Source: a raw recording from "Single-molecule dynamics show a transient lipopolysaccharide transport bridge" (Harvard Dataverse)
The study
The authors film bacteria (inferred to be live Escherichia coli) in which one subunit of the machine (LptA, B, C, D or E) is dye-labelled. By general knowledge, these proteins carry LPS from the inner to the outer membrane. Fast recordings serve tracking; slower ones, like this, serve spot lifetimes. Other recordings include arabinose induction of LptC variants or LpxC inhibition, with controls.

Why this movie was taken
It is one of many lifetime recordings, here of untreated cells. Grey is labelled LptB, the cytoplasmic ATPase of the inner-membrane complex; tag and exact dye are unknown. TIRF lights only the cell side next to the coverslip; cell outlines are not shown. 150 frames, 0.50 s apart (0 to 74.8 s), from the start of a 200 s recording; no stimulus. A spot-rich 30.7 µm square, 0.080 µm per pixel, lightly smoothed, with static background subtracted and fixed contrast; the brightest objects saturate. No bleach or drift correction. Spots are diffraction-limited and can vanish by bleaching, blinking or leaving the lit zone; some may be dye on the glass.

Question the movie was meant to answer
How long do individual LptB spots stay visible, and do they stay in place or move?

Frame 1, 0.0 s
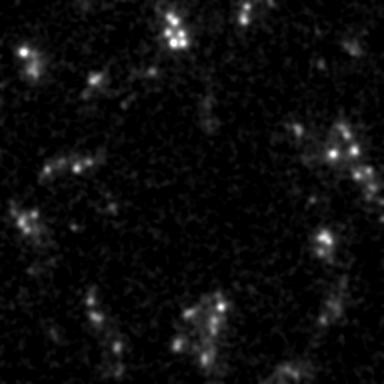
LptB is the motor of the LPS exporter. From other work, two LptB subunits sit on the cytoplasmic face of the inner membrane, bound to LptF and LptG with LptC. Their ATP hydrolysis drives LPS out of the inner membrane and along a periplasmic LptA bridge to LptD-LptE, which inserts it into the outer leaflet of the outer membrane. The movie asks how long LptB stays at one place. LptB in an intact bridge should be held nearly still by the slowly moving outer-membrane translocon, whereas an unbridged inner-membrane complex should diffuse, and free LptB faster still.

At the start, these untreated cells hold LptB both as discrete spots and as dimmer haze. Spots gather in patches separated by dark space, and one row of at least four lies in a faint band about 5 µm long, as expected for a rod-shaped cell lying along the glass. Several spots per cell suggest multiple separate LptB sites, probably at the membrane. The haze may be LptB moving during the exposure, out-of-focus molecules or autofluorescence. The brightest spots could hold several labelled LptB, or be dye on the glass. One frame cannot show which are anchored; persistence in place will be the test, with bleaching limiting every apparent lifetime.

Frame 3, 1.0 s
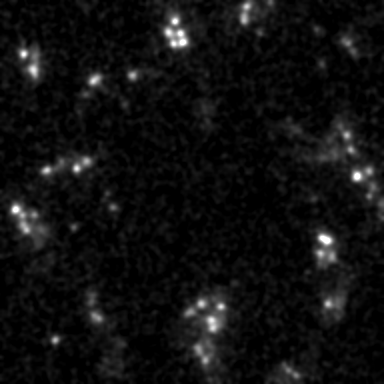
LptB already separates into molecules that hold still and molecules that do not. In the tight group of spots in one cell, most keep their positions through all three exposures, as do two spots in the rod-shaped band. This is what LptB tethered through a bridge would do, although one second is too short to exclude slow diffusion or, for the brightest, dye on glass.

Elsewhere LptB changes within half a second. One bright spot is gone by 0.5 s, and two spots in another cell last until 0.5 s, then give way to diffuse haze. Bleaching alone should leave that place darker, so haze there hints that some LptB came loose and is blurring as it moves, though other molecules could supply it. In one cell a spot gives way to a faint streak and then a sharp spot about 1.6 µm away, possibly one molecule diffusing and pausing, or two different ones. New spots also appear, so capture, unblinking or entry into the lit zone must be operating too.

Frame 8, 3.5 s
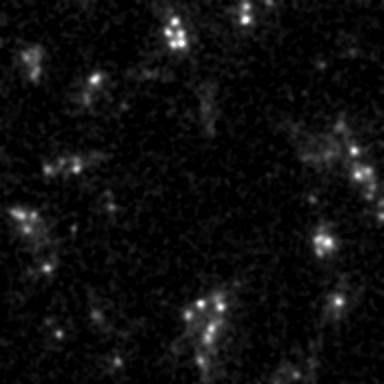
LptB now sorts into more clearly separate behaviours. All five spots in the tight group stay within about 0.1 µm for the whole interval, as do two spots in the large lower cell, strengthening the case for anchored LptB, most simply in a bridged complex, though glass-bound dye is still possible.

In that same lower cell, neighbouring spots shift and change shape between exposures, so fixed and mobile LptB probably share one envelope. Drift cannot explain this, because nearby spots stay put.

In a cell near the right side, a spot brightens, dissolves into haze by 2.0 s, and a sharp one emerges by 3.5 s about 0.9 µm away. This fits LptB loosening, diffusing and being caught elsewhere, although two different molecules would look alike. In another cell a spot vanishes at 1.5 s and returns to the same place at 2.0 s beside a streak, so one missing exposure does not prove release or bleaching.

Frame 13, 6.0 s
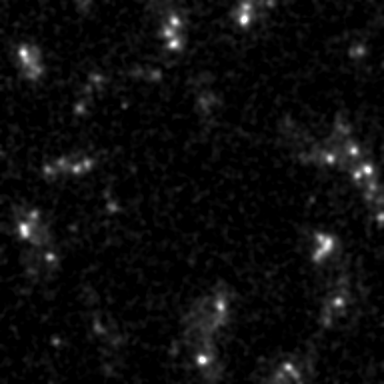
Stationary LptB is now being lost from individual sites while its neighbours stay. In the tight group, two of the five spots are gone by 5.0 s, but the other three hold their positions through 6.0 s. Drift or defocus would have affected all five, so those two probably bleached or their LptB left the site; the movie cannot say which.

The large lower cell loses most of its spots yet keeps two fixed ones over persistent haze, consistent with a few anchored LptB beside a mobile pool. The contrast is sharper between two neighbouring patches at right: LptB in the compact bright patch rearranges at every exposure, while one spot just below it stays put.

LptB may also move more slowly. In a lower-left cell, a spot holds until 4.5 s, then appears about 0.9 µm away by 6.0 s, perhaps an unbridged complex diffusing, or a second molecule. A sharp spot also emerges from haze at right by 5.5 s and persists, a possible new capture.

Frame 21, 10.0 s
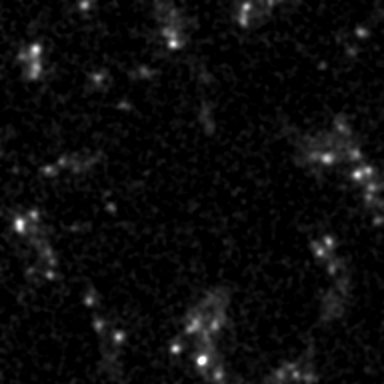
LptB keeps leaving some sites while neighbouring sites hold theirs, so individual residences are interrupted separately. In the rod-shaped cell, one LptB spot stays within about 0.1 µm through 9.5 s, then is absent at 10.0 s. This abrupt loss after a long residence could be bleaching, release from a bridge, or a dye blink, which a single dark exposure cannot exclude. LptB at that cell's left end shifts about half a micrometre, or alternates between two nearby sites. Of two dimmer spots in another cell, one is gone by 7.5 s and its place stays dark, which is simplest as bleaching, while its partner remains.

In the cell below the compact patch at right, the fixed spot gives way to haze by 8.5 s, again permitting release into a mobile pool.

LptB also gains sites: in the lower-left cell a spot sharpens and holds from 8.5 s, possibly a new capture, while another below it wanders. The brightest spot in the large lower cell has not moved, so it remains either firmly anchored LptB or dye on glass.

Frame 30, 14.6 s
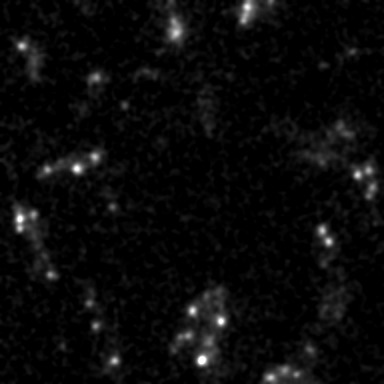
LptB is taking up new sites as well as leaving old ones, so the population is turning over. In the large lower cell, most spots give way to haze by 12.0 s. Sharp ones then settle at two other places, one holding from 12.6 s and the other from 13.6 s, consistent with capture from a mobile pool, though dye recovery could do the same.

In the rod-shaped cell, LptB is dim at 10.5 s and bright again from 11.0 to 14.6 s at the site that emptied at 10.0 s, to within 0.1 µm. A dark spell of about a second with return to the same spot is most simply a blink, though a quickly refilled vacancy would look the same. Blinking or reuse also fits the right-hand cell, where one spot comes and goes at the same place beside a steady one.

Slower movement shows too: a lower-left spot creeps about 0.8 µm in 3 s, then disappears, while two neighbours barely shift. This is probably inner-membrane diffusion of unbridged LptB. In the upper-right patch, a bright spot gives way to a streak, then haze.

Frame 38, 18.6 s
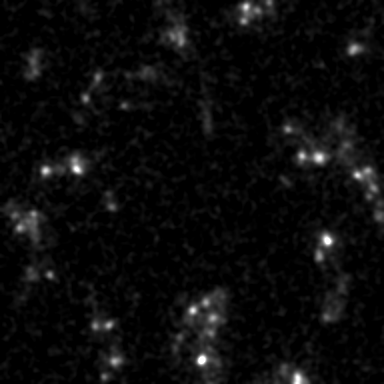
LptB keeps switching between held and mobile states, and capture is clearest in the upper-right cell. There diffuse haze gives way by 15.6 s to two spots about 1.5 µm apart. The left one stays within about 0.1 µm through 18.6 s, which fits mobile LptB joining a bridge, although dye recovery could look similar. The right one smears at 17.1 s and otherwise shifts by up to half a micrometre, as expected of LptB that is confined but not held.

The two recently occupied sites in the large lower cell now differ. One holds through 18.6 s; the other is nearly empty by 15.1 s as a spot appears about 1 µm away, stays through 16.1 s and is then lost. That could be one LptB hopping, or two molecules, so not every capture leads to a long stay.

In the rod-shaped cell, LptB has occupied the central site since 11.0 s, while its right-hand neighbour fades by 16.6 s. The steady spot in the right-hand cell brightens sharply at 18.6 s, perhaps because a second labelled LptB arrived. In the upper-left cell, a spot is lost by 17.1 s but haze remains.

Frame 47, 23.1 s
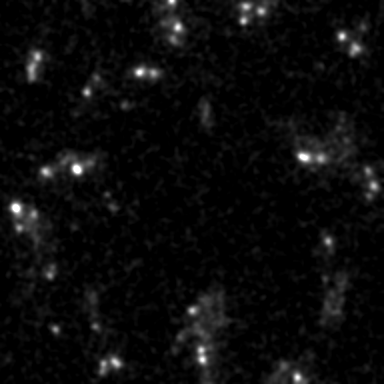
LptB residences now span a wide range of lengths, even side by side in one membrane. In the rod-shaped cell, a spot sharpens between two long-held ones by 19.1 s, keeps its place through 21.1 s and is only haze by 22.1 s, while both neighbours stay. This fits a brief capture ending in release, though bleaching among other mobile LptB would look similar. In the upper-right cell the left site has been occupied since 15.6 s, whereas its partner is absent around 22.1 s; the spot seen at 23.1 s lies about half a micrometre closer, so a different position or molecule is likely.

The extra brightness at the steady right-hand site is gone by 20.1 s but a dimmer spot remains, as expected if a second labelled LptB left or bleached. The brightest spot in the large lower cell likewise loses about a third of its signal by 20.6 s without moving, so it probably held more than one labelled LptB. In the cell below the right-hand site, one spot emerges from haze by 19.1 s and dissolves by 21.6 s, and a second is sharp only at 20.1 s, perhaps failed captures.

In the left cell, a new bright spot wanders about half a micrometre, suggesting loose confinement. An isolated spot sharp from 20.6 s, without surrounding haze, could be dye on glass.

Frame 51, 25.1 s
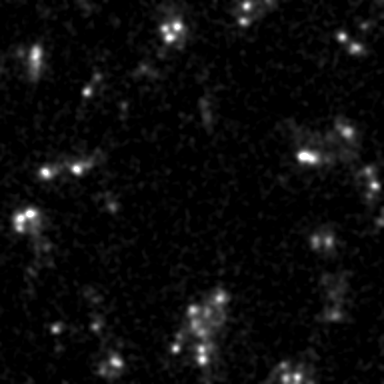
LptB release and capture continue side by side, and this interval shows both most clearly in separate cells. In the upper-left quarter, two neighbouring LptB spots about 1.1 µm apart hold until 24.1 s, then give way to one faint spot and by 25.1 s to weak haze. Losing both within a second suggests loosened, mobile complexes, but two bleaching events or movement out of the lit zone would look similar.

In the large lower cell, haze instead resolves into several spots: one at the upper end stays within about 0.3 µm from 24.1 s, while the one at lower left is seen only at 25.1 s. Its older spots do not move, so refocusing is unlikely and capture from a mobile pool is plausible.

In the rod-shaped cell, central LptB persists while a right-hand neighbour sharpens for about a second, then smears, another possible brief capture. The left site of the upper-right cell is still occupied, now about 9 s after it filled.

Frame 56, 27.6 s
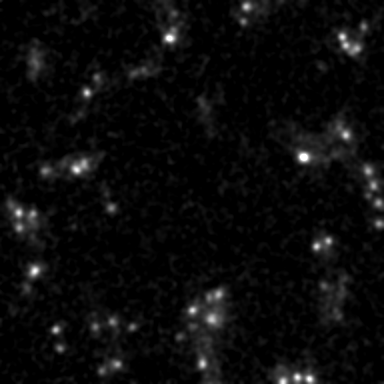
LptB is being taken up at new sites in several cells while older sites are lost, so held and mobile pools keep exchanging. The clearest loss is in the large lower cell. Its brightest site, fixed since about 4 s, is still occupied at 26.1 s and empty at 26.6 s, together with the neighbour above it, ending roughly 22 s of occupancy. A spot at 27.6 s lies about 0.4 µm away, so the same position was not refilled. Another site in that cell has not moved, so defocus is unlikely; release or bleaching would fit.

In the same cell, a site near the middle fills at 26.6 s and holds through 27.6 s. The upper-end spot noted earlier was only weak by 25.6 s and returned at 26.6 s, so it was not a continuous residence.

Below the bright cluster in the left cell, diffuse LptB gives way to two spots at 26.6 s. They shift and dim, then leave one bright spot at 27.6 s, which fits hopping before capture, although different molecules could supply each image.

In the upper-right cell, a third spot joins by 26.1 s and stays; the left site is now about 12 s old. Near the top, two of three clustered spots are lost by 26.1 s as haze remains beside the fixed third. Central LptB in the rod-shaped cell still holds.

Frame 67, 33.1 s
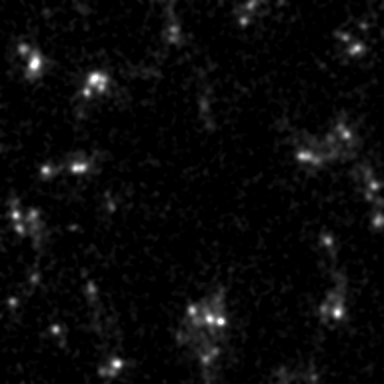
LptB is now being concentrated at or near sites it already uses, although many individual occupancies remain short. In the rod-shaped cell, the long-lived central site brightens strongly by 29.6 s, stays bright to 31.1 s, then dims into two spots about 0.5 µm apart. This fits one or more labelled LptB joining briefly beside a held one, though dyes recovering from dark states would look alike. In the upper-left quarter, at least three spots gather beside one that never moves.

Sites are also reused: in the cell below the steady right-hand spot, one place fills at 29.6 s, is haze at 31.1 s and refills by 33.1 s, fitting repeated capture or blinking.

Other LptB stays put. The left site in the upper-right cell only dims at 28.6 s and is still occupied within about 0.2 µm at 33.1 s, some 17 s after it filled, and the fixed spot in the large lower cell never moved. The possible captures noted at 27.6 s in the left cell and mid-large cell were brief: the first is weak and the second gone by 28.6 s, though spots later returned there.

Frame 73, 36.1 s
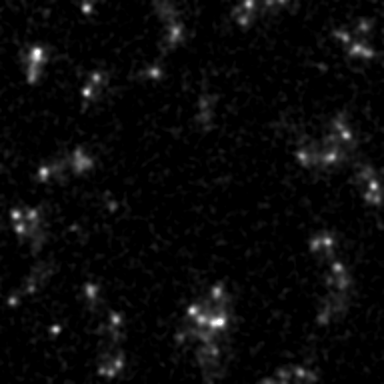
LptB at a long-watched held site now gives way to mobile or dark LptB. In the rod-shaped cell, the central pair holds through 34.6 s, one weaker spot remains at 35.1 s, and only shifting haze is left by 36.1 s. The left-hand spot stays, so drift is unlikely. Release fits, ending roughly 24 s of unbroken occupancy, or about 35 s if the dark spell near 10 s was a blink. Bleaching among other mobile LptB would look similar, and several molecules may have shared that residence.

The cluster in the upper-left quarter was also brief: its brightest member dims by 33.6 s and two spots remain, including the fixed one. The site refilled at 33.1 s in the lower-right cell is haze by 34.1 s.

Meanwhile LptB takes up an upper-end site in the large lower cell by 34.6 s and remains near it through 36.1 s, possibly a loose capture. Left of that cell, a spot shifts over 1 µm by 35.1 s, then stays, possibly one complex diffusing before being caught.

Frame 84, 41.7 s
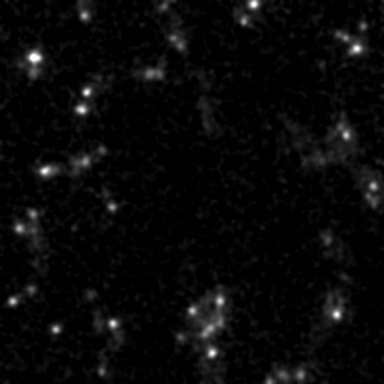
LptB takes up new sites while two long-held ones are lost. In the upper-left cell, a spot appears in the haze by 40.7 s and is among the brightest in the field at 41.7 s without shifting, perhaps several labelled LptB together or dye landing on the glass. In the upper-left quarter, a faint spot about 1.5 µm below the one that never moves appears by 38.2 s, stays within about 0.3 µm and is bright at 41.7 s. In the large lower cell, a lower site fills faintly by 38.2 s, sharpens by 39.2 s and stays. These fit mobile LptB joining bridges, though dye recovery could look similar.

In the upper-right cell, the left site fades to haze by 37.1 s, ending about 21 s of occupancy, while its upper neighbour holds. The steady right-hand spot, in place for at least 30 s, brightens at 40.7 s, then is nearly gone at 41.7 s. Either could be release or bleaching.

In the rod-shaped cell, the left-hand spot is brightened from 38.2 to 40.7 s without shifting, perhaps because a second labelled LptB joined it, while spots and haze rearrange along the rest of the rod. The large cell's upper-end site dims and reappears and ends about 0.7 µm away, so it was not a stable residence.

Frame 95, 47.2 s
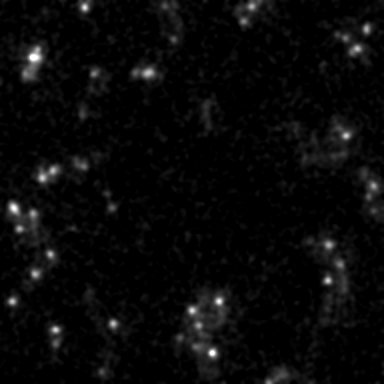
LptB lets go of two long-held sites, and what follows looks more like wandering than exact refilling. In the upper-left quarter, the long-fixed spot is down to faint signal by 42.2 s after about 22 s, and the newer one below it is haze by 43.7 s. From 44.7 s spots appear at several places in that cell; at 46.2 s two lie within about 0.2 µm of the old positions, but both are weak or displaced by 47.2 s. Recapture at the same bridges or blinking remains possible, yet LptB passing through would look alike. The steady right-hand spot is also gone by 42.2 s, leaving shifting spots.

In the large lower cell, LptB keeps three sites throughout, including the upper one after its earlier shift, while a brief neighbour beside the bottom site is sharp from 43.7 to 44.7 s and gone by 46.2 s. The bright spot in the upper-left cell has not moved.

A spot near the left edge appears by 45.2 s and brightens in place, a probable capture. At lower right, a bright spot dissolves by 43.7 s; two spots form elsewhere in the haze by 46.2 s and persist. In the rod-shaped cell, the left-hand spot slips about half a micrometre and gains a neighbour, so its hold has probably loosened or its occupant changed.

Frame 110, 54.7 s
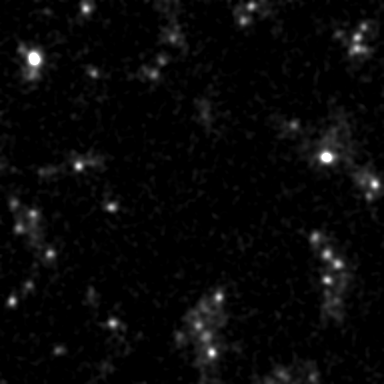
LptB empties and then repopulates one cell around a site that never lets go. In the lower-right cell, one of the two spots formed at 46.2 s holds its place through 54.7 s, now over 8 s. Above it only one LptB spot is left by 48.7 s, faint haze shows at 49.7 and 51.2 s, and a spot is present briefly between, at 50.2 and 50.7 s. From 52.2 s spots re-form there, and three stand sharp by 54.7 s. This fits mobile complexes slowing or binding beside an anchored one, though dye recovery or entry into the lit zone could contribute.

In the large lower cell, the bottom site still holds while the upper-left site, fixed since about 12 s, fades from 48.2 s, ending roughly 36 s of occupancy. In the upper-right cell, the site filled near 25 s is lost at 52.7 s after about 27 s. Release or bleaching fits both. LptB is then faintly visible at another place in that cell at 53.2 s and saturates near it at 54.7 s. A jump this large suggests several labelled LptB together, or dye landing on the glass.

The fixed spot in the upper-left cell also saturates, from 50.7 s, without moving, perhaps as another labelled LptB joined. In the rod-shaped cell, the left end becomes haze but LptB occupies a site farther along by 53.2 s.

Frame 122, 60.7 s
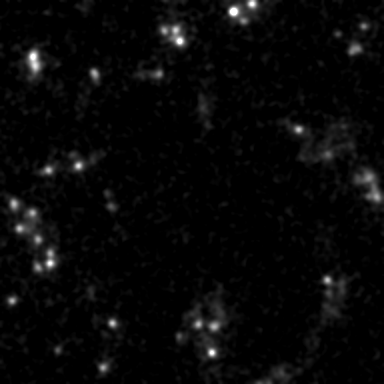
LptB empties most of one cell again while its anchored neighbour stays. In the lower-right cell, the three spots that had re-formed above the held one are lost by 56.7 s. One returns within about 0.2 µm of a lost spot at 57.7 s and lasts until 59.7 s, fitting recapture or blinking. The held spot has now stayed put for about 14 s, so those gatherings were short-lived and probably not bridged complexes.

In the patch above, the saturating spot is replaced by two dim ones by 55.7 s, is bright again at 57.2 s for one exposure, then gives way to haze. This flickering favours brief co-occupancy, dye blinking or dye touching the glass over long-lived binding. In the upper-left cell the saturating spot drops sharply at 59.2 s but a dimmer one remains in place, as if one of several labelled LptB there bleached or left.

Elsewhere LptB accumulates. The cell that held the tight group at the start, mostly haze since about 29 s, gains a bright pair at 55.7 s, and one member keeps its place to 60.7 s. The left cell goes from about four spots to seven, probably by capture. The rod's left end refills by 58.7 s beside a site held since 53.2 s. The large lower cell's bottom site has held over 20 s, while an upper one lasts only from 55.7 to 59.7 s.

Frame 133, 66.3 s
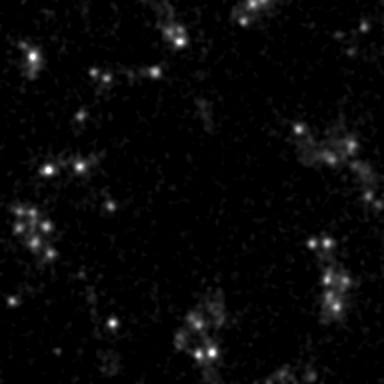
LptB refills the cell it had largely emptied, again around the site that never lets go. In the lower-right cell, a spot forms about 1.4 µm beside the held one by 61.7 s and stays, another settles near the upper end by 62.8 s, and four more spots are visible by 66.3 s. The held spot has now stayed put for about 20 s. Mobile complexes being captured in succession would explain this, though dye recovery could contribute.

In the rod-shaped cell, LptB at both occupied sites brightens by 63.3 s, then dims without shifting, perhaps as extra labelled LptB briefly joined. Most held spots in other cells do not brighten in step, so a change of focus across the field is unlikely, although this cell alone could have shifted in the lit zone.

Above the rod, one LptB spot appears at 63.8 s and moves about 1 µm by 66.3 s, as expected for an unbridged membrane complex. In the large lower cell, the bottom site persists beside a new neighbour present from 62.8 s. At lower left, a spot gives way to haze by 64.3 s while its upper neighbour stays, permitting release.

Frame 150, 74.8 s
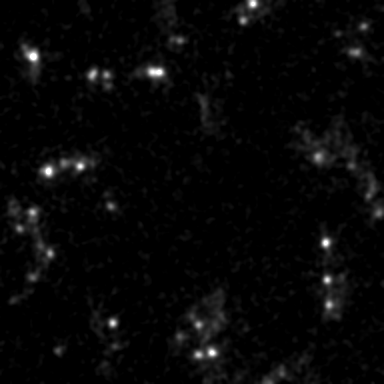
LptB closes the movie still split between long-held and short-lived occupancy, and the rod-shaped cell gives cleaner evidence for local arrival. There the right-hand site, occupied since about 53 s, saturates at 67.8 and 69.3 s, then dims without moving. Its neighbour does not brighten, so for this episode a shared focus change is unlikely; another labelled LptB probably joined briefly, or a dark dye recovered.

In the lower-right cell, an upper site is empty from 67.8 to 73.3 s, then refills within about 0.2 µm, fitting reuse of a binding position or a long dark state. Below it, one spot of the side-by-side pair persists while its partner fades by 73.3 s.

The mobile LptB above the rod shifts about 1 µm, returns, disappears and reappears nearby before being lost, suggesting confined movement or alternating sites.

The large lower cell's bottom site has now lasted roughly 36 s, as expected of anchored LptB, although replacement of molecules there could be hidden and bleaching still limits measured lifetimes.

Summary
From other work, LptB dimers power the inner-membrane motor that pushes LPS along an LptA bridge to the outer membrane (PMC8727689). At least some outer-membrane proteins, such as OmpA, show no long-range diffusion (PMC3637615), so a bridged LptB should stay nearly still and an unbridged one should diffuse. In these untreated cells LptB showed both behaviours side by side throughout, with steady spots beside shifting spots and haze. The tight upper group had lost most of its members by 10.0 s, and that cell, hazy from about 29 s, regained a bright pair at 55.7 s. LptB occupied the rod's central site until 35.1 s, broken only by a dark spell near 10 s. In the large lower cell one site held from about 4 to 26 s, another from 12 to 48 s, and a third from about 39 s to the end. The upper-right cell kept one site from 15.6 to about 36 s and another from about 25 to 52 s. In the lower-right cell, spots formed and vanished around one site held from 46.2 s to the end. Detected spots fell by roughly a fifth and total signal by about half, so losses were only partly offset by new arrivals or dye recovery. The simplest picture is repeated capture and release plus bleaching, but molecules were not followed continuously enough to prove exchange.

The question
The movie answers this partly. LptB spots last from a single exposure to the whole 75 s, and most are short. Of spots seen in more than one exposure, only about one in twenty held for 20 s or more, and a second LptB recording measured in the same way gave nearly the same fraction. Many held spots stay within about 0.1 to 0.2 µm, while others shift by about 1 µm or dissolve into haze. At least three sites, one in the left cell, one near the top edge and an isolated one below the rod-shaped cell, are occupied in every exposure, though the isolated spot could be dye on glass. True lifetimes remain unresolved, because bleaching, blinking, replacement at a site and the end of this excerpt limit them, and 0.5 s sampling blurs fast motion.

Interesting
1. LptB can return to a site after a dark gap. The rod's central site recovered within 0.1 µm after about a second near 10 s, most simply a blink. A site in the lower-right cell refilled within about 0.2 µm after 67.8 to 73.3 s. The rest of the bridge might outlast LptB and recapture it. Confidence is low, since blinking fits and wandering spots also pass near old sites. Co-imaging LptD with LptB, and measuring blinking in fixed cells, would test this.

2. Held sites change brightness without moving. The rod's right-hand site saturated at 67.8 and 69.3 s while its neighbour did not, which makes a shared focus change unlikely. The upper-left cell's spot, fixed from 40.7 s to the end, brightened at 50.7 s and dropped sharply at 59.2 s. A second complex or another labelled LptB may join for seconds. The changes are clear but their cause is uncertain. Two-colour LptB labelling and calibrated step counting could distinguish arrival from dye recovery.

3. One probable cell near the upper middle shows only haze, with no bright spot in any exposure. Its LptB could be mostly unbridged, or the haze could be autofluorescence, poor labelling or defocus. Confidence is low. Unlabelled controls, cell outlines, faster tracking and a growth marker would help.

